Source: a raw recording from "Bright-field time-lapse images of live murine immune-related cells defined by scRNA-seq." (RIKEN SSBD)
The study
The depositors filmed single live mouse cells without labels, isolated each with an automated cell picker and profiled it by single-cell RNA sequencing, which gave its type. One set covers three lines (T cell, leukemia, hematopoietic progenitor), apparently imaged as a mixture (inferred from the file name); another covers primary CD4+ T, CD8+ T and B cells.

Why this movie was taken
It is one of many recordings pairing a cell's appearance over time with its sequencing-defined type, and was not chosen for any event. This cell was assigned to the T cell line. Greyscale transmitted light, one focal plane, Nikon Ti2-E inverted microscope, 20x objective; brightness is optical contrast and depends on focus, not a reporter. One panel, 30 frames, 1 min apart, 0 to 29 min. The field is a 32 x 32 µm crop, enlarged 4x (bicubic) from 100 x 100 px, so 0.08 µm per pixel as shown, but real sampling is 0.32 µm; contrast is fixed. The crop appears re-centred on the cell in each frame (inferred), so travel cannot be read. No treatment is recorded; medium, temperature and substrate are unknown.

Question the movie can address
How do the outline, surface and internal texture of this cell look over 29 min, and do they change?

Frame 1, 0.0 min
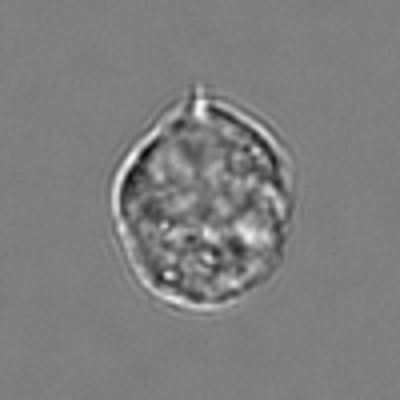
This is a single living mouse T cell, identified by its own transcriptome as belonging to the T cell line. At about 14 by 16 µm it is much larger than a resting primary T cell, typically 6-8 µm, as expected of a growing, cycling line. In lymphocytes generally, a thin actomyosin cortex under the plasma membrane sets the outline: contractile tension rounds the cell, while local actin assembly pushes out ruffles, microvilli or a leading edge, often with a narrow tail or uropod opposite. A large nucleus fills most of the cell, and mitochondria, vesicles and lipid droplets crowd the remaining cytoplasm. Nothing is labelled, so contrast reports refractive index and focus. The recording asks how steady this organisation is over half an hour without a recorded stimulus.

The cell now looks intact, with a continuous, sharp edge and no blebs. It is rounded but not symmetric: the membrane tapers at one pole into a short, narrow projection, perhaps a retraction fibre, small uropod or microvillus bundle. Refractile granules gather toward the opposite half, while the half near the projection is smoother, so the nucleus probably lies there, though no nuclear envelope is clear. One frame cannot say whether this polarity reflects migration.

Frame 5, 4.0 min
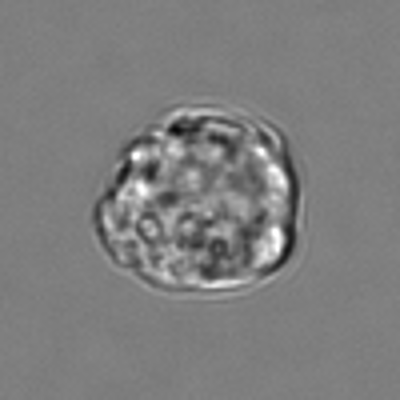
The T cell is remodelling its surface continually, on a scale of a minute or less. The narrow projection gives way to a blunt knob at 1 min as the body elongates. The cell is rounder with a scalloped rim at 2 min, draws out a pointed corner at 3 min with a small bulge elsewhere, and by 4 min is compact again, with a broad lobe and folded margins. Local actin assembly pulled back by cortical contraction probably drives this; pressure-driven blebbing could contribute. Some of the change may be the cell rolling, since at 1 min the granular half and the protruding pole appear to have turned together.

Granules still cluster opposite or away from the main protrusion. That weakens the earlier uropod suggestion, because T-cell uropods usually hold mitochondria and endo-lysosomes (PMC13503823), with the nucleus ahead. From 2 min, ring-like bodies up to about 2 µm stand out there, probably vacuoles, endosomes or lipid droplets, though focus affects their visibility. The main body stays about 15-17 µm across with a continuous edge, so it shows no sign of swelling or lysis, although the knob at 1 min and the corner at 3 min stretch the whole profile to about 19-20 µm.

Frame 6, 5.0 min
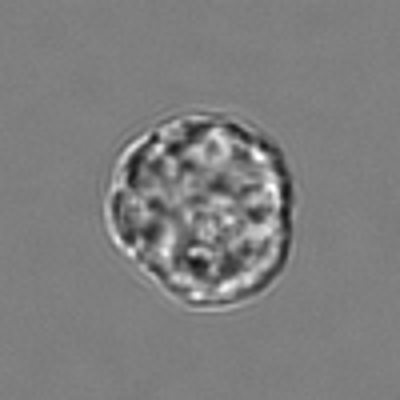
The T cell has drawn its surface back in, consistent with cortical tension outpacing protrusion for the moment. The broad lobe and folded margin of 4 min are gone, and the outline is nearly round, about 14.5 by 15.5 µm, with a smoother rim and one flattened, slightly indented flank. The projected area is perhaps a tenth smaller, which need not mean lost volume, because a cell that rounds up or turns shows a smaller profile.

The interior changes just as much. The ring-like bodies are no longer recognisable, and coarse mottling now fills the smoother half too. Several organelles dissolving together within a minute is unlikely. More probably the cell rolled or shifted in height, carrying them out of the focal plane; one crescent beside a dark spot near the margin may be such a body seen at another depth. The granule polarity noted earlier may therefore depend partly on viewing angle. The edge remains continuous, with no obvious blebs.

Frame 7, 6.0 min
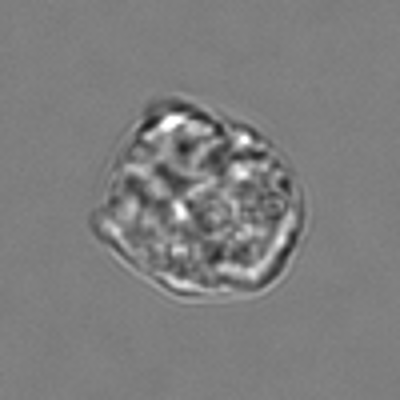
The T cell protrudes again within a minute of rounding up, so the compact state at 5 min was a brief phase rather than a lasting relaxation. A blunt lobe about 6 µm wide now bulges from one pole with a notch at one side of its base, a small pointed knob projects from another flank, and the opposite margin has become angular. The profile widens to roughly 16 µm each way. Local actin assembly probably pushes the lobe out while neighbouring cortex stays contracted; pressure-driven bulging through weaker cortex remains possible, since one frame per minute cannot separate them.

The interior again has two textures: coarse, smoother patches toward the lobe and finer granules in the half away from it. A faint ring-like body, about 1.5 µm across, shows near the granular margin. This fits the idea that such organelles were out of focus at 5 min, although it cannot be matched to an earlier ring. The edge remains continuous, with no sign of lysis.

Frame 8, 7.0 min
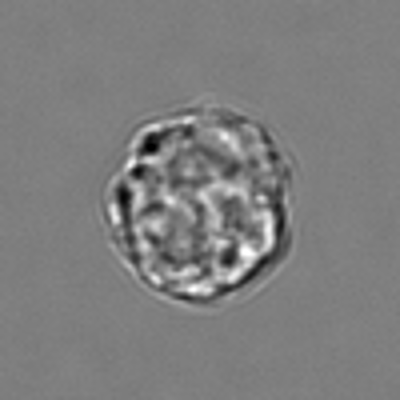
The T cell has contracted back to a compact form, so over the last three minutes it has alternated: rounded at 5 min, lobed at 6, rounded again now. The broad lobe and the pointed knob are gone and the profile has narrowed to about 15 by 15.5 µm, probably because cortical tension reabsorbed the lobe or because the cell turned it out of view. The surface is not fully relaxed: one flank is scalloped into shallow bulges with dark pockets beneath, which are probably folds of slack membrane, and a faint thin fringe lies outside the opposite flank.

Coarse mottling again replaces the fine granules, as it did at 5 min. Compact shape and coarse texture thus recur together, which favours the cell rolling or changing height as it rounds over any rebuilding of its organelles. A smoother, partly arc-bounded area 4-5 µm across could be part of the nucleus, but this is a guess. The edge remains continuous.

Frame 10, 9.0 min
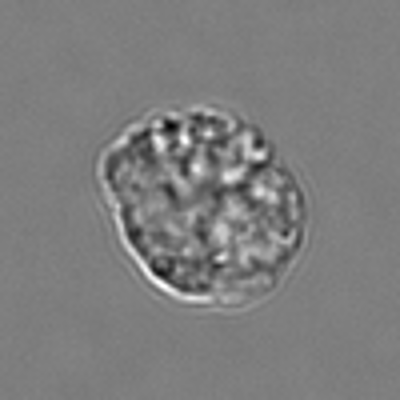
The T cell stays contracted through 8 min, then expands its profile again within a minute. It first tightens to about 14 by 14.5 µm, its most compact state so far, while still bearing a small knob about 1.5 µm wide on one flank. By 9 min it is elongated to roughly 17 by 14 µm, with a blunt corner at one end, a broad lobe at the other and a notch where the lobe begins. The lobe's low-contrast border may be a thin sheet of new cytoplasm. Renewed actin assembly probably drives this while the cortex holds the notch; pressure-driven bulging or turning of the cell could contribute.

At 8 min most of the rounded cell is finely grained, so the earlier pairing of compact shape with coarse texture only partly holds. Coarse dark bodies about 1-1.5 µm wide remain near the knob, within 1-2 µm of the dark pockets at 7 min, so some of those pockets may be organelles as well as folds. At 9 min coarse refractile granules still gather along that knobbly side, beside the notch. The cell thus keeps an organelle-dense side through this reshaping, which argues against free tumbling. A ring-like body about 1.5 µm across lies by the opposite, smoother edge. The cell edge remains continuous.

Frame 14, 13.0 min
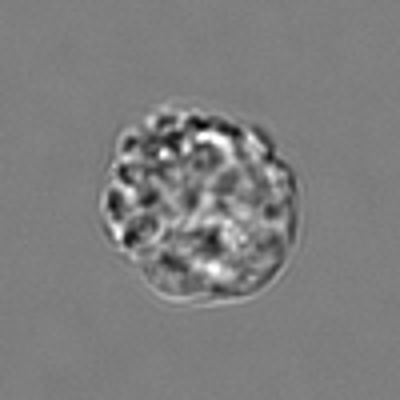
The T cell passes through its strongest elongation so far, then contracts again over about two minutes. At 10 min it measures roughly 18.5 by 13 µm, with a shallow waist, deeper on one flank, between two lobes. By 11 min it is a broad wedge with one notch, and by 12 min nearly round at about 15.5 µm. Because the waist disappears rather than deepening, this is not cytokinesis. A local band of cortical actomyosin probably squeezed cytoplasm into the lobes, then tension evened out.

Rounding leaves a rougher surface: at 13 min about half the margin is scalloped into knobs over dark pockets, probably folds or small ruffles, though small blebs are possible; the opposite side stays smooth. Two dark spots, one central and one near the smooth flank, keep similar positions from 11 to 13 min. Wholesale rolling is therefore unlikely over these two minutes, and the roughening looks like genuine surface remodelling. An oval, ring-bounded body about 3 µm long by the knobbly margin may be a vacuole or a fold seen face-on.

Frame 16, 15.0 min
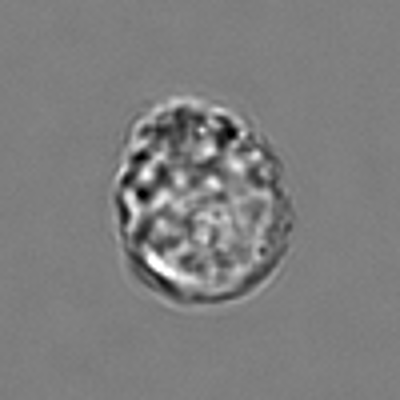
The T cell smooths out much of its scalloped margin and draws itself into an egg shape while keeping the same rough and smooth sides, so its surface relaxes without losing its axis. At 14 min it is still about 16 µm across, with a blunt corner and stepped bulges along the rough side. By 15 min those bulges have flattened and the profile is roughly 17 by 14 µm, probably because slack membrane was taken up as the cortex narrowed the cell.

Coarse granules now fill the rough half. A finer-textured region, about 8-9 µm across, fills the other half behind a smooth, crescent-lined margin. It could be the nucleus pushed toward that pole, although no envelope is resolved.

A clear ring-like body with a dark core, about 2 µm wide, appears near the smooth side at 14 min. It may be the dark spot seen there since 11 min, now at another depth, so it need not be new. At 15 min a smaller dark core with a partial bright rim lies about 1.5 µm farther along the same flank, probably the same organelle. This steady drift suggests the cell is turning slowly, by perhaps 10-20° a minute, with some change in height. The central dark spot can no longer be traced at 15 min.

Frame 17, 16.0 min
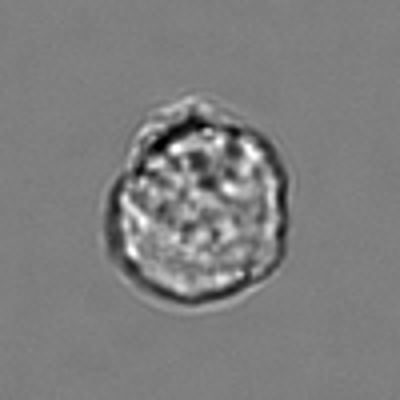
The T cell rounds its main body to about 14.5 µm across while a thin, peaked cap, roughly 8 µm wide and 2 µm high, stands out at the formerly granule-packed pole. A dark band separates this pale, nearly granule-free cap from the granular cytoplasm, and a notch marks one side of its base. The cap is probably an actin-rich ruffle or thin sheet that excludes organelles. It could instead be slack membrane left behind as the body contracted, because the cell's overall length barely changes (about 16.5 µm). Its irregular, pointed outline makes a single smooth bleb less likely.

The coarse granules have given way to finer texture, with larger dark spots remaining mainly in the half nearest the cap, so the rough-to-smooth axis persists weakly. A darker, more continuous rim suggests a shift in height, which may explain much of the interior change. The putative nuclear region at 15 min is no longer distinct, so that assignment remains unsupported.

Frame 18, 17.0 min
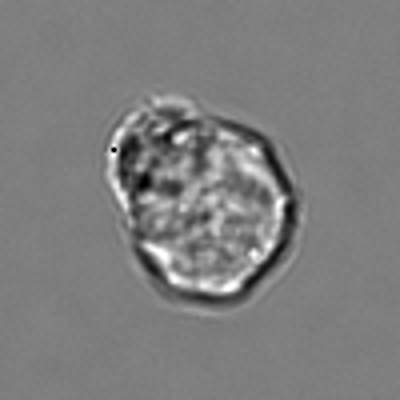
The T cell turns its thin cap into a broad, filled lobe within a minute, so the cap now looks more like the start of an outgrowth than slack membrane left by contraction. The lobe spans roughly 10 µm at its base and has a mostly rounded, pale edge. Much of the dark band that separated it from the body has gone, and dark, granular material now lies close behind the edge, so cytoplasm and perhaps organelles have probably moved in. The profile lengthens by just over 1 µm and narrows by about as much, to roughly 18 by 14 µm, consistent with cortical contraction in the body squeezing cytoplasm toward this pole. Actin assembly at the lobe's edge could contribute. The smoother outline makes a pressure-driven, bleb-like bulge more plausible than at 16 min.

The opposite pole keeps a thick, dark rim and finer texture, so the same axis persists in the cell. The protruding pole and the dark material behind it have swung together by roughly 30-40°, however, so the cell probably turned somewhat as the lobe filled. The lobe's paler border suggests thinner cytoplasm or a different height. Some tilting is therefore possible.

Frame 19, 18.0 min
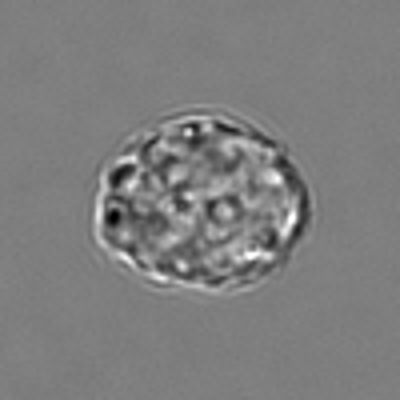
The T cell absorbs its lobe into the main body within a minute: the shoulder at the lobe's base is gone, leaving a continuous egg shape of about 17 by 14.5 µm. Cytoplasm has probably filled the lobe further until it and the body share one contour, or cortical tension has evened out across the junction. The cell's length has barely changed, so the lobe seems to have merged rather than been fully pulled back. The pale-edged pole still faces a darker-rimmed one, but this axis has turned by very roughly 40°, so the cell probably rotated, or the protrusive site shifted along the cortex.

Two dark bodies, 1-2 µm across, now sit just beneath the pale-edged pole, supporting the idea that organelles can enter this region. A ring-like body about 2.5 µm wide appears near the centre, probably a vacuole, endosome or lipid droplet. Much of the thick dark rim has disappeared as well, so a height change probably brought it into view; new formation is unlikely.

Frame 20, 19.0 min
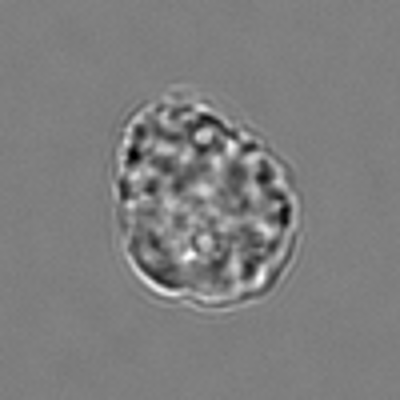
The T cell switches its long axis almost crosswise within a minute, so the egg shape at 18 min was another brief state. It has shortened by about 3 µm along the former long axis and extended by about 3 µm across it, giving a blunter, more angular form of roughly 18 by 14 µm, including a faint, granule-free bump about 3 µm wide at the narrower end. Cortical contraction may have shifted to the former poles and pushed cytoplasm sideways. The cell could equally have turned by 70-90°, because its narrower, bump-bearing end now points crosswise too. The bump is probably a small ruffle or incipient protrusion, though a bleb is possible. One flank is flattened and the opposite margin has a shallow notch, beside which a pale fringe may be a thin fold of membrane.

Coarse dark granules now line both flanks and fill the narrower half, while the centre stays finer. Two ring-like bodies, each about 2 µm wide, lie toward opposite ends. One could be the central ring from 18 min, but a simple in-plane turn does not clearly account for the ring together with the dark marginal bodies. Tilting or internal movement is therefore likely, and neither ring can be called new. The cell edge remains continuous.

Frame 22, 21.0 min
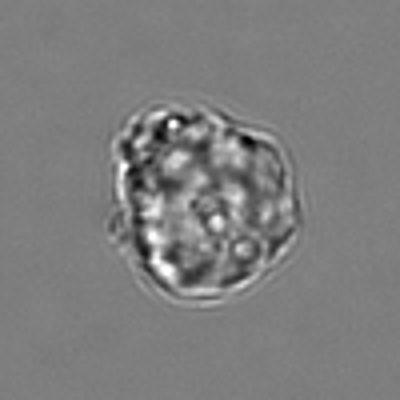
The T cell pushes out a side lobe and takes most of it back within two minutes. By 20 min the earlier bump is gone and the main body is nearly round. A lobe about 6 µm wide now stands out from one flank, its contents less coarsely granular than the dark cluster beside it and set off from the body by a dark band. By 21 min only a knob about 2-3 µm wide remains there, against a straightened margin. A bleb that filled and was then pulled in by reassembling cortex would fit this timing, but so would an actin-driven ruffle.

A shallow notch, broad shoulder and blunt corner meanwhile form elsewhere, so cortical tension remains uneven. A ring-like body about 2 µm wide and a bright central body stay within roughly 1 µm of their 20-min positions, and dark granules remain at the same pole. Wholesale rolling is therefore unlikely over that minute, and the lobe's loss looks like true retraction. The ring's persistence supports a discrete organelle, probably a vacuole, endosome or lipid droplet.

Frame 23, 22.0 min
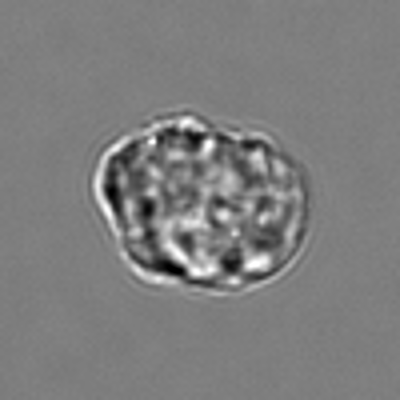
The T cell absorbs the last of its side knob and bulges beside it, lengthening crosswise to about 17 by 14.5 µm. Measured from the bright central body, the flank that was straight at 21 min now lies about 2 µm farther out. The formerly granule-packed pole draws in by about 1 µm and the blunt corner rounds off. Cortical contraction along one axis has probably pushed cytoplasm into this flank, whose broad, smooth edge fits pressure-driven bulging, though actin assembly could contribute.

The central body and the shallow notch keep nearly the same relative positions, so wholesale rolling is unlikely. Yet the granular pole loses its coarse clusters behind a thicker, darker-lined rim, and the ring-like body is no longer recognisable. A dark body about 2 µm wide lies within roughly 1.5 µm of its former place, perhaps the same organelle at another depth. A modest tilt or height change probably accompanies the reshaping, so granule loss cannot be inferred.

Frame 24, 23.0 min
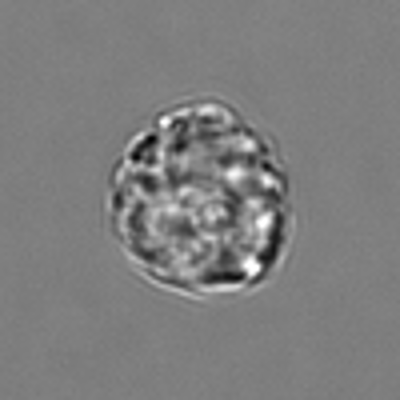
The T cell reverses its sideways extension within a minute. It narrows by almost 3 µm across the axis that had just lengthened and extends by about 1.5 µm across the other, giving a profile of roughly 14 by 16 µm. The broad, smooth bulge of 22 min is gone, and a low cap about 7 µm wide rises at one pole, with stepped, scalloped shoulders on both sides. Cortical contraction has probably shifted to the bulging flanks, pushing cytoplasm toward this pole and crumpling slack membrane into folds; small actin ruffles or blebs could also form the scallops. The opposite pole stays smooth, so the cell again has rough and smooth sides.

A ring-bounded body about 3 µm wide with a bright, grainy core lies near the earlier central body, perhaps the same structure at another depth. The surrounding granules cannot be matched, so rotation or tilting may account for part of the switch in long axis. The edge remains continuous.

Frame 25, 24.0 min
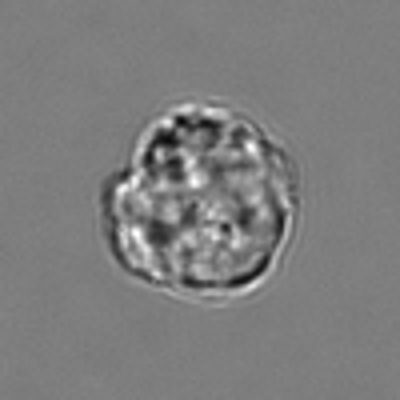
The T cell merges its low cap and one of the stepped shoulders into a single dome about 10 µm wide, while the flanks that had narrowed spread again by just over 1 µm, giving a profile of roughly 15.5 µm each way. A sharp notch now separates the dome from a bulging shoulder. Cytoplasm has probably filled the folded cap while contracted cortex holds the notch, much as the cap at 16 min became a filled lobe by 17 min. Dark, granular material packed just behind the dome's edge fits this.

On the opposite flank, a faint, granule-free fringe about 5 µm long and 1-1.5 µm wide replaces the scalloped shoulder. It is probably a thin actin-rich ruffle or flattened membrane fold; its uneven texture makes a single smooth bleb less likely.

The far pole remains smooth and dark-rimmed, so the rough-to-smooth axis persists and wholesale rolling is unlikely. The ring-bounded body is no longer recognisable, although bright grains and a small dark spot lie near its place, perhaps the same structure after a slight tilt or height change.

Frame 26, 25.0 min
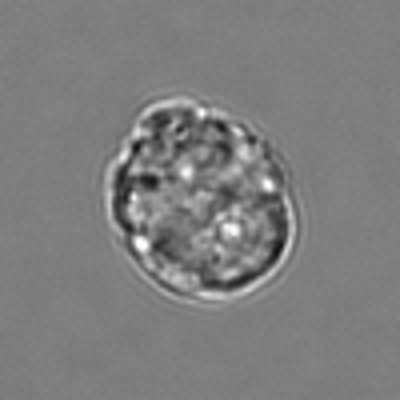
The T cell takes up most of the folds left at 24 min, apparently evening out cortical tension without losing its axis. The sharp notch is now a shallow step, the bulging shoulder beside it has flattened, and the pale fringe on the opposite flank is gone, leaving a finely beaded edge. These were probably slack membrane or small ruffles drawn back into the cortex. The broad dome has reduced to a cap about 5 µm wide beside a small indentation, and the profile lengthens to roughly 17 by 14.5 µm, so residual protrusion stays at the same rough pole.

A bright core inside a faint ring about 3 µm wide lies within about 1 µm of the dark spot and grains seen at 24 min. This supports the idea of one structure, perhaps a vacuole or droplet, seen at different depths. Another bright body nearer the cap also barely moves, and the far pole stays smooth and dark-rimmed. Rolling is therefore unlikely, but a slight height change could explain why the dark material behind the dome looks sparser.

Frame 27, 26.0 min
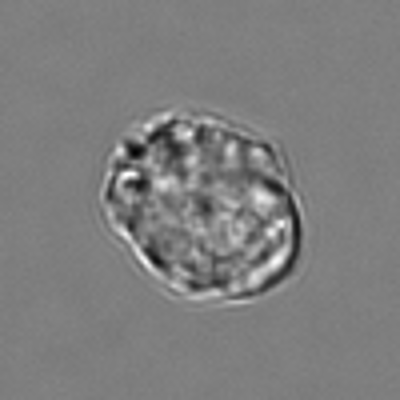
The T cell draws in its cap and lets a different flank bulge, so the active part of its surface shifts within a minute. The cap at the rough pole is now a low, uneven margin. On an adjacent flank, a pale, low-contrast shoulder about 4 µm wide stands outside a dark band, while the flank across the cell flattens to slightly concave. The profile stays roughly 17 by 14.5 µm but its long axis turns, as expected if uneven cortical tension redistributes cytoplasm. The shoulder could be a small bleb or an actin-rich ruffle.

Two dark bodies near the rough side stay within about 1 µm of their former places, one now beside a bright crescent, which argues against wholesale rolling. At the smooth far pole, however, the edge reverses contrast. The bright-cored ring loses its bright core, and only a faint, broken ring remains within about 0.5 µm of its place. A tilt or height change there is therefore more likely than loss of the organelle, and it may also exaggerate the axis shift.

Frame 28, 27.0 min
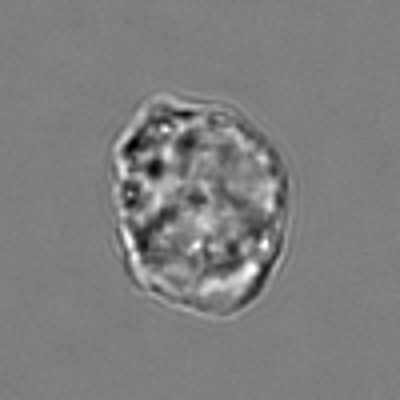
The T cell squeezes in across its flanks and extends at both ends, reaching about 18 by 14 µm, a clear elongation though well short of the waisted form at 10 min. The pale shoulder of 26 min is gone, leaving a gently curved, beaded flank. At the rough pole, the low margin becomes a cap with two blunt corners joined by a nearly straight, pale edge about 5 µm long. Cortical contraction of the flanks probably pushes cytoplasm toward both poles; the corners fit local actin-rich protrusions or folds better than a rounded bleb. The smooth pole bulges too, with a nearly granule-free zone outside a bright internal crescent.

A central dark spot stays within about 1 µm of its earlier place, and dark bodies remain clustered at the rough side, so wholesale rolling is unlikely. A dark-ringed body about 1.5-2 µm across, with a bright core, lies about 1 µm from the crescent-marked body of 26 min, perhaps the same organelle at another depth.

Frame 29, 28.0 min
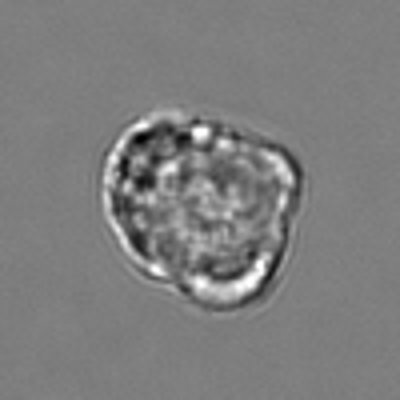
The T cell relaxes part of its elongation: it widens by about 1.5 µm but shortens by less than 1 µm along its long axis, leaving an angular profile of roughly 17.5 by 15 µm whose long axis has turned slightly. Both corners of the rough-pole cap round into one smooth dome, probably as cortical tension takes up the ruffles or folds. The smooth pole becomes a rounded lobe about 7 µm wide with a notch on one side, and a neighbouring flank bulges above a shallow indentation. Contracted cortex at these indentations, with cytoplasm pressed outward between them, would explain the smooth contours; actin assembly could contribute.

Dark bodies stay clustered at the former rough side, one within about 1.5 µm of a likely match at 27 min, so wholesale rolling is unlikely. The dark-ringed body and central spot are lost in finer grain, and the smooth-pole crescent is thicker and more continuous, which suggests a slight tilt or height change. The finely textured centre may include the nucleus, but no envelope is resolved.

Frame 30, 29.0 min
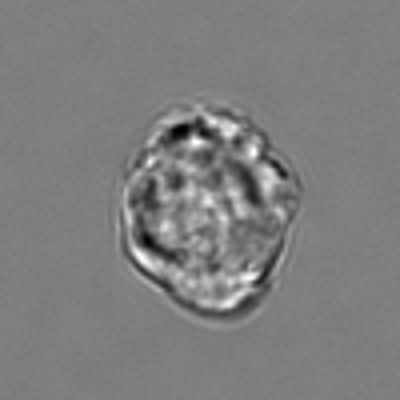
The T cell swings back toward elongation within a minute, narrowing to about 14 µm and lengthening to 17 µm. The smooth dome of 28 min is gone; its flank has drawn in and the neighbouring margin is scalloped, probably as contracting cortex folds slack membrane. On the opposite flank, a pale, granule-poor shoulder about 3 µm wide lies outside a curved dark band, perhaps a bleb or ruffle. The lobe at the smooth pole blends into the body as its notch shallows. A dark streak inside one flank stays within about 1 µm, arguing against wholesale rolling, but other dark bodies cannot be matched, so some tilt is likely.

Over 29 min the main body has fluctuated between roughly 13 and 18.5 µm across, or up to 19-20 µm with the early knob and corner, without a lasting trend, division or lysis. This fits a living cell with a continually remodelled cortex. Fine texture changes as readily, and much of that probably reflects depth and orientation. The coarse dark bodies are steadier: from about 7 min they have stayed mainly on one side of the cell, despite a brief swing at 19 min, so a loose organelle polarity outlasts the individual shapes.

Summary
A T cell's shape reflects a balance between its contractile actomyosin cortex and local outward growth, by actin assembly or by pressure-driven bulging. In this unlabelled cell the balance shifted from minute to minute. The cell began rounded with a narrow projection (0 min), which became a blunt knob at 1 min. It then alternated between compact forms (5, 7 and 8 min) and lobed ones (6 and 9 min). It elongated most at 10 min, to about 18.5 by 13 µm, and was nearly round by 12 min. A thin cap at 16 min filled into a lobe by 17 min and merged with the body by 18 min. The long axis then switched almost crosswise by 19 min, by reshaping or turning. A side lobe rose and mostly retracted at 20-21 min. From about 7 min the coarse dark bodies stayed mainly on one side, apart from a brief swing at 19 min. Protrusions often arose on that side but also appeared elsewhere, as at 9 and 26-29 min. Membrane folds probably supplied and took up surface throughout. No division or lysis occurred.

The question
The movie answers this partly. The outline and surface clearly change: the cell is rounded with a projection at 0 min, notched and knobbly at 9 min, a smooth egg at 18 min, domed with a pale fringe at 24 min, and scalloped at 29 min. Body dimensions fluctuate between about 13 and 18.5 µm, reaching 19-20 µm with the early knob and corner, without a lasting trend. Internal texture also varies between coarse granules, finer mottling and ring-like bodies, but most internal detail cannot be matched from one minute to the next, and one focal plane cannot separate organelle movement from tilting or height change. Persistent landmarks at 11-13, 20-22 and 24-28 min, and the lasting dark side, show that some reshaping is not wholesale rolling. Migration cannot be judged in a re-centred crop.

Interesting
1. The cell repeatedly elongates and then rounds or changes axis (9-12, 18-19 and 22-23 min). Cortical tension may shift around the cell in recurring pulses, although turning could explain some switches, especially at 18-19 min. The reversals are clear, but periodicity is unproven and sampling is coarse. Filming every few seconds with a myosin II reporter, with and without blebbistatin, would test this.

2. Pale caps become filled lobes or domes within a minute (16-17 and 23-24 min). An actin ruffle may open the space before cytoplasm flows in, or the cap may be a bleb. Confidence in the filling is moderate and in the mechanism low. Fast imaging of actin and membrane would show whether actin is present as the cap forms or arrives later. Myosin inhibition would help, but Arp2/3 loss alone could mislead, because it triggers blebbing in primary T lymphocytes (PMC7028084).

3. Dark bodies keep to one side from about 7 min, and protrusions often arise there (16-17, 24 and 28 min). This could be an organelle-rich, uropod-like pole, despite the earlier doubt, since mitochondria and endo-lysosomes gather in the uropod of migrating T cells (PMC13503823). Confidence in the persistent side is moderate, because focus and oblique light could contribute, although another T-line cell from the same plate does not share its direction. Confidence in the uropod identity is low. Uncropped 3D tracking with nuclear, centrosome and phospho-ERM labels would show whether the polarity is real and related to travel.

